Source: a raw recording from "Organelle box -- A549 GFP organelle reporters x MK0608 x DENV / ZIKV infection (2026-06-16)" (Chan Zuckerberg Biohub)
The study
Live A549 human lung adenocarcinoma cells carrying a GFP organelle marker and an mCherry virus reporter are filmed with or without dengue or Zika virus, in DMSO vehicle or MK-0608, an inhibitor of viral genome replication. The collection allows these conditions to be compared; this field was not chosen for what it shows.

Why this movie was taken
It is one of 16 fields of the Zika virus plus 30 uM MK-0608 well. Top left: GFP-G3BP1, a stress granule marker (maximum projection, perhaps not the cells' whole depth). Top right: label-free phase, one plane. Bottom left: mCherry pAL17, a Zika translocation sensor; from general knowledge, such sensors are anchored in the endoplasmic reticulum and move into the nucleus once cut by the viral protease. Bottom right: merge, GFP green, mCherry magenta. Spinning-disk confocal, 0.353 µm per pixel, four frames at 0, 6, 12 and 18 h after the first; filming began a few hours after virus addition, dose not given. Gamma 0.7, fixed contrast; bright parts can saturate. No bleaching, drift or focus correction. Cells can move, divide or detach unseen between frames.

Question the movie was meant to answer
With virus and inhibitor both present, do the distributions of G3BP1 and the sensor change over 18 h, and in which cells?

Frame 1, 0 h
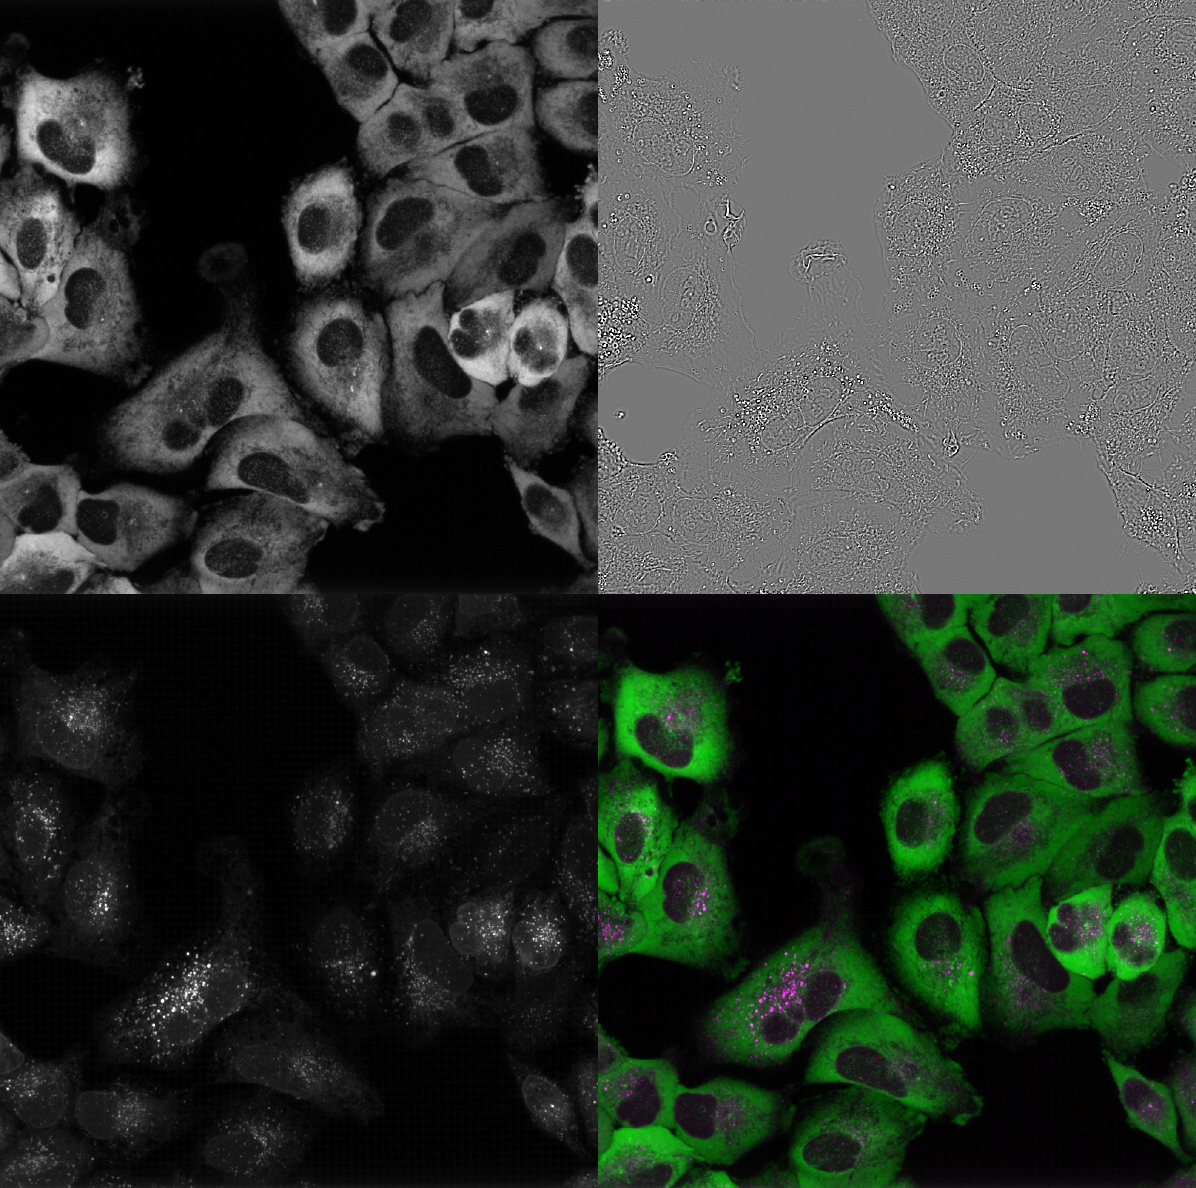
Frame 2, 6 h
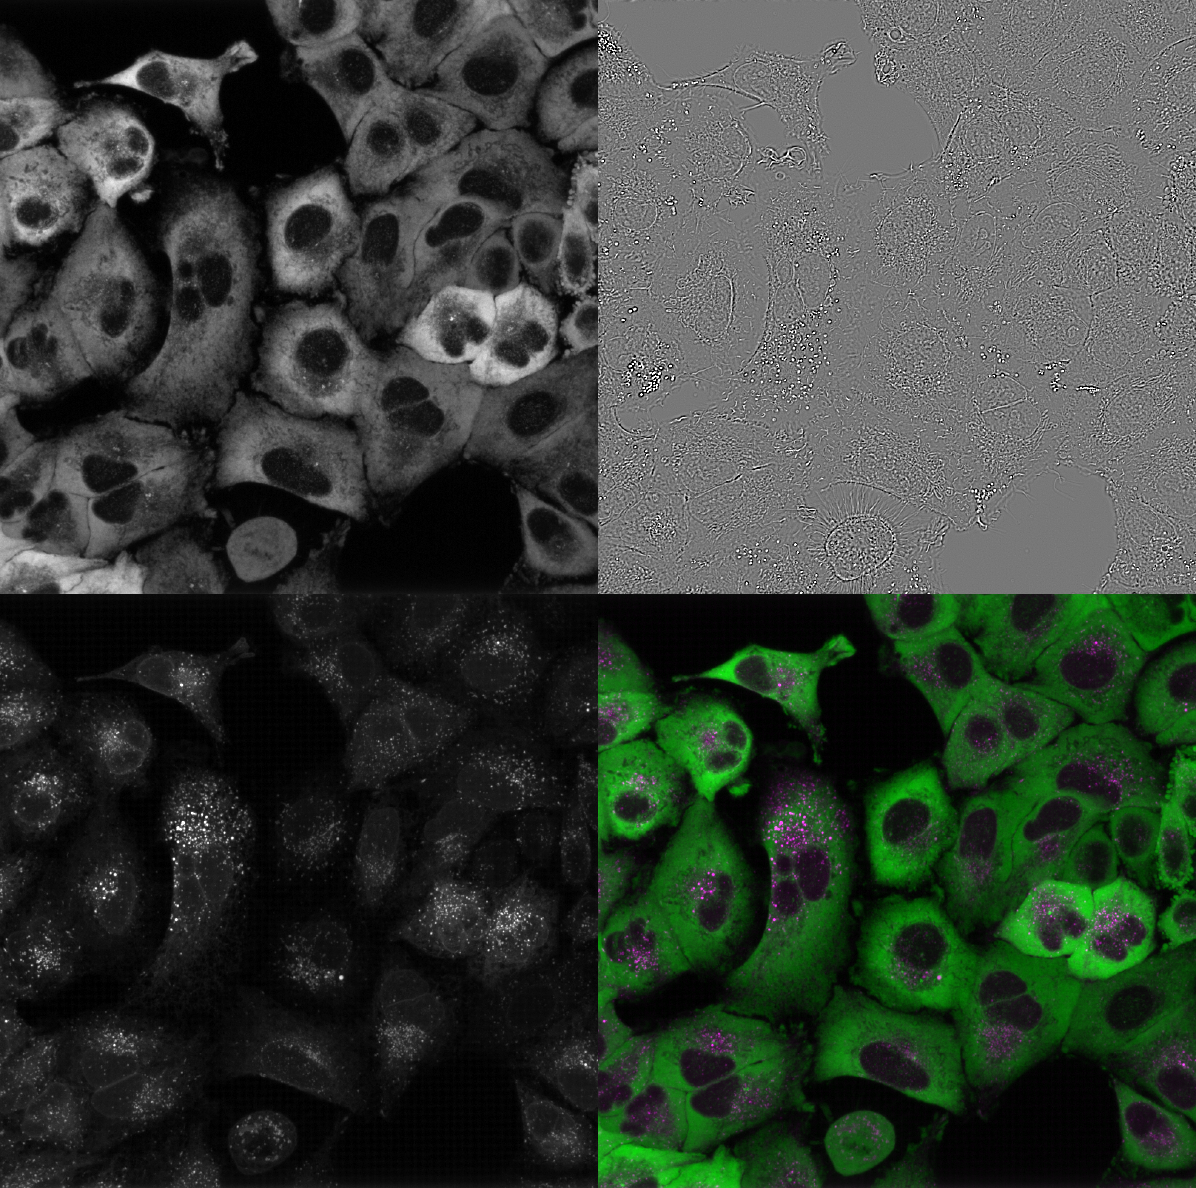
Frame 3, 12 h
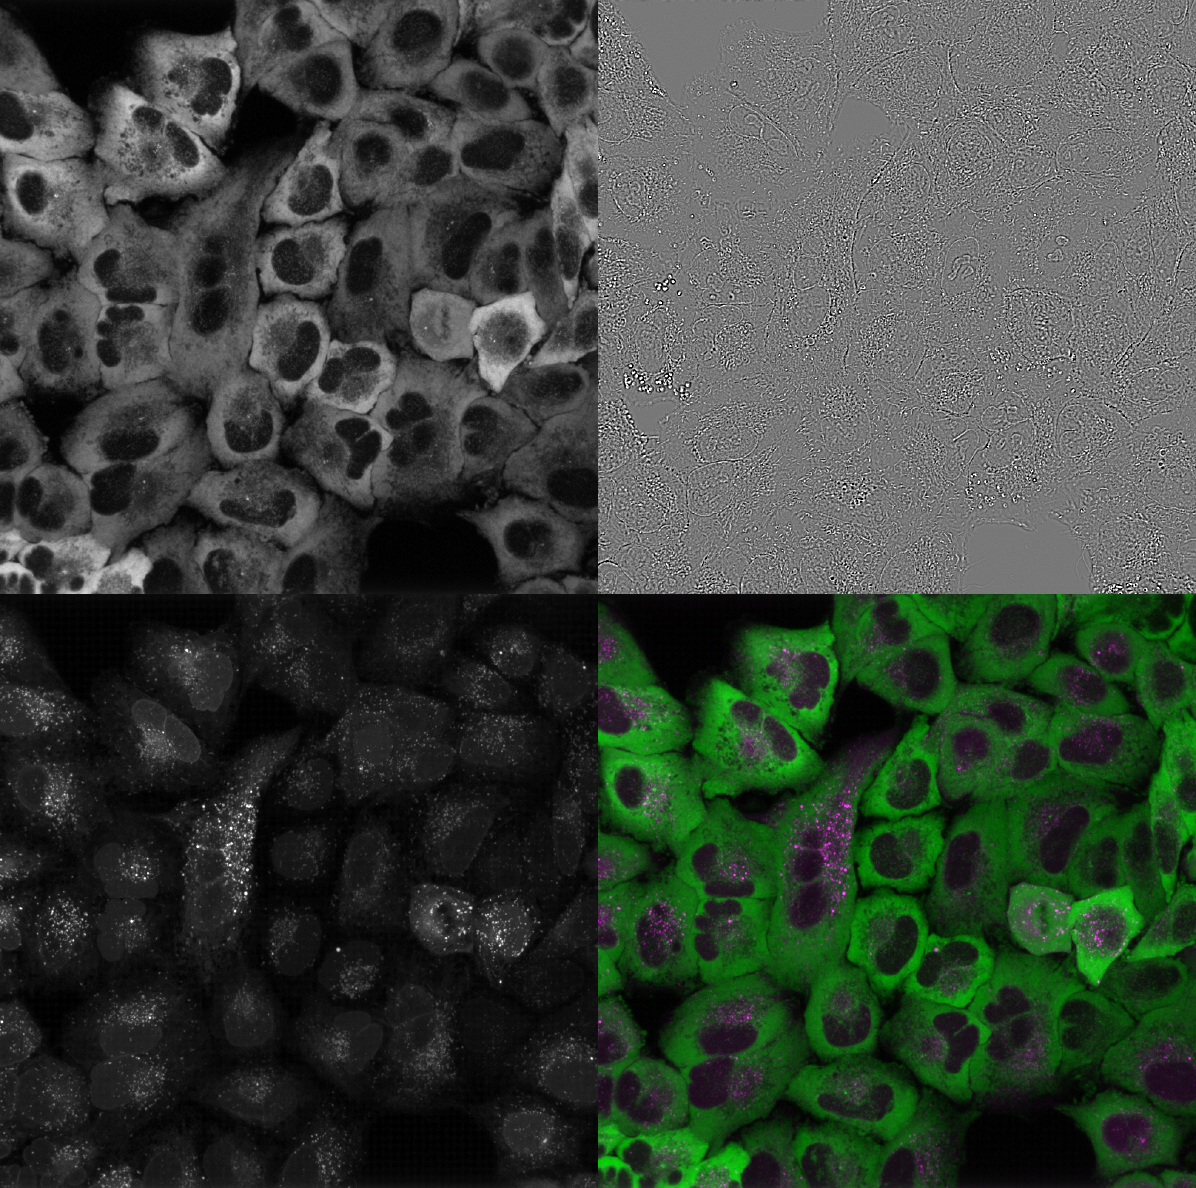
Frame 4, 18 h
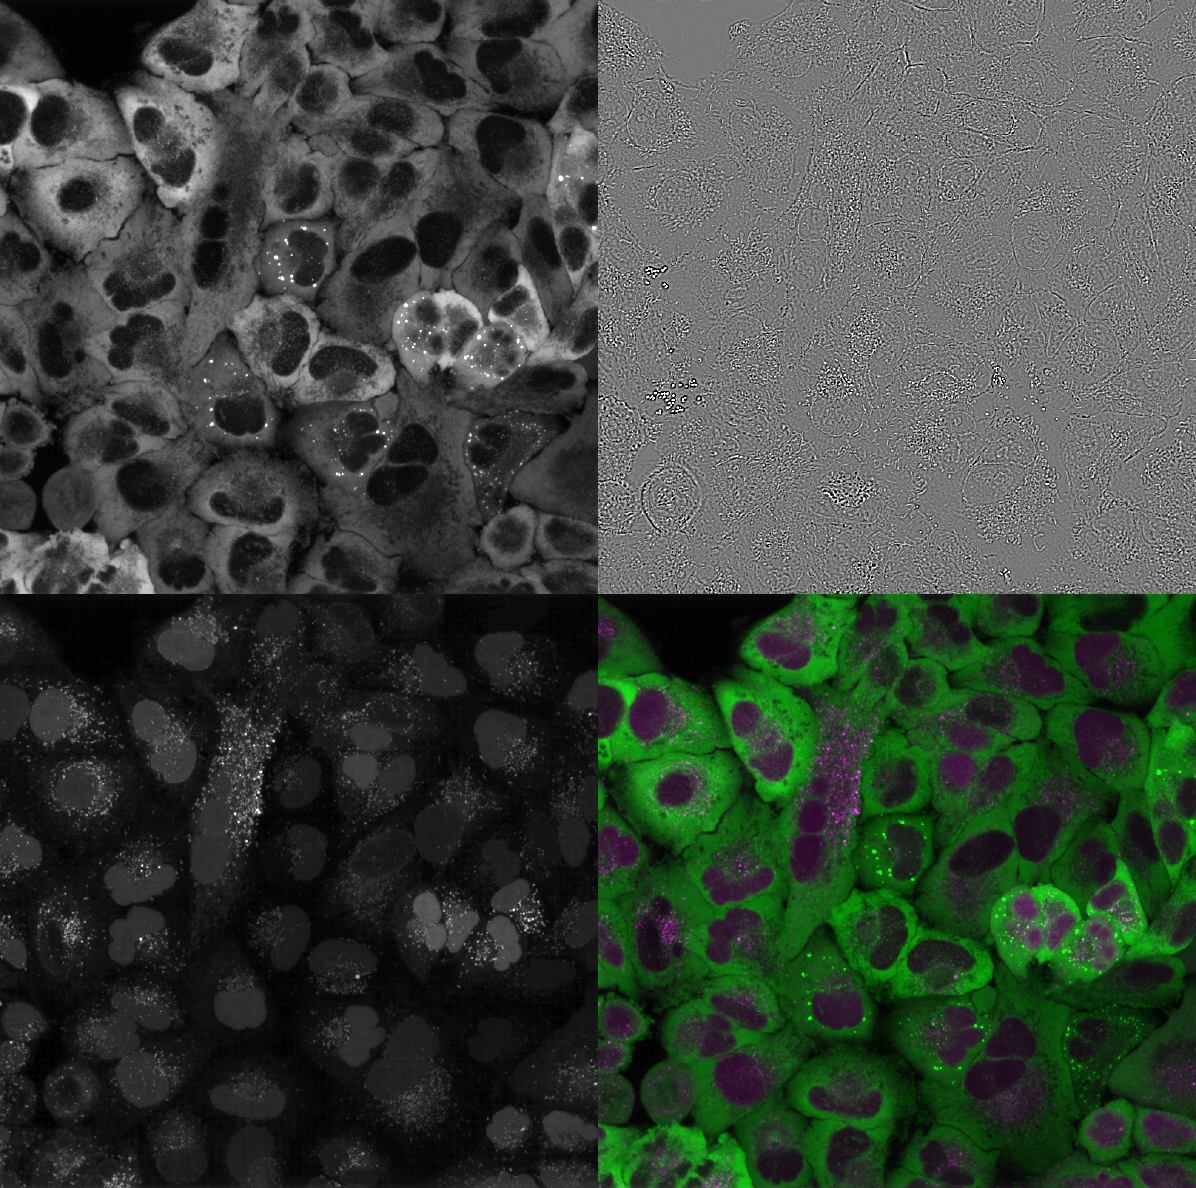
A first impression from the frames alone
Sensor release runs ahead of, and far wider than, stress granule assembly, even among apparently related cells. Frames: at 18 h about half of nuclei are filled with mCherry, but only seven or eight cells have G3BP1 granules. The four small neighbours all have nuclear mCherry above their cytoplasm, yet only one has granules. Established: protease cutting needs translated viral polyprotein, whereas PKR-driven granules need enough double-stranded RNA, and Zika can restrain granules. Inference: with the polymerase inhibited, many cells may make protease while their double-stranded RNA stays below the PKR threshold. Alternatives are oscillating granules caught in an off phase, or viral suppression of assembly. A drug that separates protease output from RNA sensing would be informative.

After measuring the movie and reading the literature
Zika protease signal outruns granules, especially with drug
In two fields of lung cells given Zika virus plus a replication inhibitor, 48 of 105 cells showed the viral protease signal but only 9 of those 48 had G3BP1 granules; infected cells without the drug showed the same mismatch less strongly (34 of 61 had granules at an earlier time), and a simple difference in timing is not excluded.

The mCherry sensor is expected to enter the nucleus once the Zika protease cuts it, so it reports translated viral protein. G3BP1 granules are a host response, commonly to double-stranded RNA. The first reader saw far more cells with sensor release than with granules. What would settle the cause, frequent imaging and stains for double-stranded RNA and its sensors, is not available here.

The observation holds. At 18 h 33 of 53 nuclei exceed twice their cytoplasm, which none of 35 uninfected cells did; 6 of the 33 have granules. At 12 h 8 of 39 were already positive while the spot count stood at the uninfected level. One granule cell of seven fell below the sensor cut, so the order is shown for the field, not each cell. The four bright neighbours stem from two cells at 6 h and are probably two sister pairs; nuclear signal about doubles and is nearly equal in all four, yet only one has granules.

A second drug field gave 3 of 15. Two uninfected fields show neither feature, one measured and one by eye. The mismatch also exists without drug: 27 of 61 sensor-positive vehicle cells lacked granules at 12 h, and at 18 h the granule-free ones had the higher sensor ratio. Release without granules is therefore not a drug effect in itself.

The proportion differs: 9 of 48 with drug at 18 h, 34 of 61 in vehicle at 12 h. These frames were compared because sensor-positive cells are few one frame earlier. At low and middle nuclear signal it is 4 of 40 against 28 of 45; in the strongest cells it is 4 of 7 against 5 of 14, no difference. Limited RNA copying, enough for protease but not for condensation, would fit, but is inferred. A plain lag is about as likely, and the second drug field is visibly less advanced. There is one well per condition, scoring was unblinded, fields may overlap, and cells were treated as independent.

Projection or reduced image size could hide granules in both conditions, and so inflate the granule-free count, but should not by itself create the difference. The PKR step is doubtful: wild-type A549 are reported to answer double-stranded RNA with RNase L bodies that contain G3BP1, and these images cannot tell the two apart.

The record has no paper. The nearest paper opened found granules in about 10% of Zika-infected Huh7 cells. What remains new is the live comparison with a protease sensor under an inhibitor, which eight searches did not find.

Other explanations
1) Plain lag, drug cells simply younger after release: about 0.4, as likely as the best explanation. For: 6 h sampling; DMSO granule fraction rises from 18/34 to 27/37 between 12 and 18 h; D6_2 is less advanced. Against: main drug field had 8/39 sensor-positive one frame earlier, DMSO 2/31 and 2/29; gap remains at equal low and middle nuclear signal. 2) Viral suppression of assembly: about 0.1 as main cause. For: Zika is reported to restrict granules; DMSO granule-free cells have the highest N/C. Against: does not by itself predict fewer granules with less replication. 3) Pulsing granules caught off: about 0.05. Against, weakly: DMSO fields remain granule-rich at 12 and 18 h by eye; individual cells were not tracked. 4) Direct drug effect on granule assembly: about 0.05, untested; no stressed, uninfected, drug-treated cells exist here. 5) Imaging: a projection that misses depth, or reduced image size, could hide granules in some cells and inflate the granule-free count; it applies equally to DMSO, so it should not create the difference unless cell height differs. Cytoplasm over the nucleus could mimic nuclear signal, but N/C above 2 in 0/35 uninfected cells speaks against it. Bleaching or drift would not fill nuclei. 6) Naming: the granules may be RNase L bodies; compatible with any of the above, not decided by the images.

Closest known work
Nearest opened: PMC6613768 (passages read): fixed Huh7, 24 h; about 10% of Zika cells (found by dsRNA) have TIA-1 granules, 1-25% across markers; Fig. 1 caption says these are plotted. Same: most infected cells lack granules. Left as new: live sensor, polymerase inhibitor, discordant probable sisters. PMC10830107 (passages read): wild-type A549 make G3BP1-containing RNase L bodies in response to dsRNA, RNase L-knockout cells make stress granules; no sensor timing. PMC9640912 (opened, but returned only one Methods passage): live dengue protease-cleavage ER reporter; no granule result seen. Abstract only: PMC10653888 (eIF2alpha phosphorylation in dengue/Zika peaks at 24 h and needs PKR), PMC9388085 (PKR condensates precede translation repression), PMC7008361 (RNase L bodies differ from stress granules).

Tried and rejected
Automatic nuclear segmentation: outlines caught gaps and Golgi-side cytoplasm; numbers discarded. Field-wide spot size to separate stress granules from RNase L bodies: median 4-6 pixels in all conditions including uninfected, uninformative. Cytoplasmic G3BP1 level as a predictor among sensor-positive cells: none (p=0.22-0.96). Nuclear sensor as predictor: only D6_2 (p=0.02, three granule cells). Per-cell spot counts of the four neighbours: contaminated by adjacent cells. Not run: per-cell tracking through DMSO, D6_2 at 12 h, and DMSO C6_5 at 18 h.

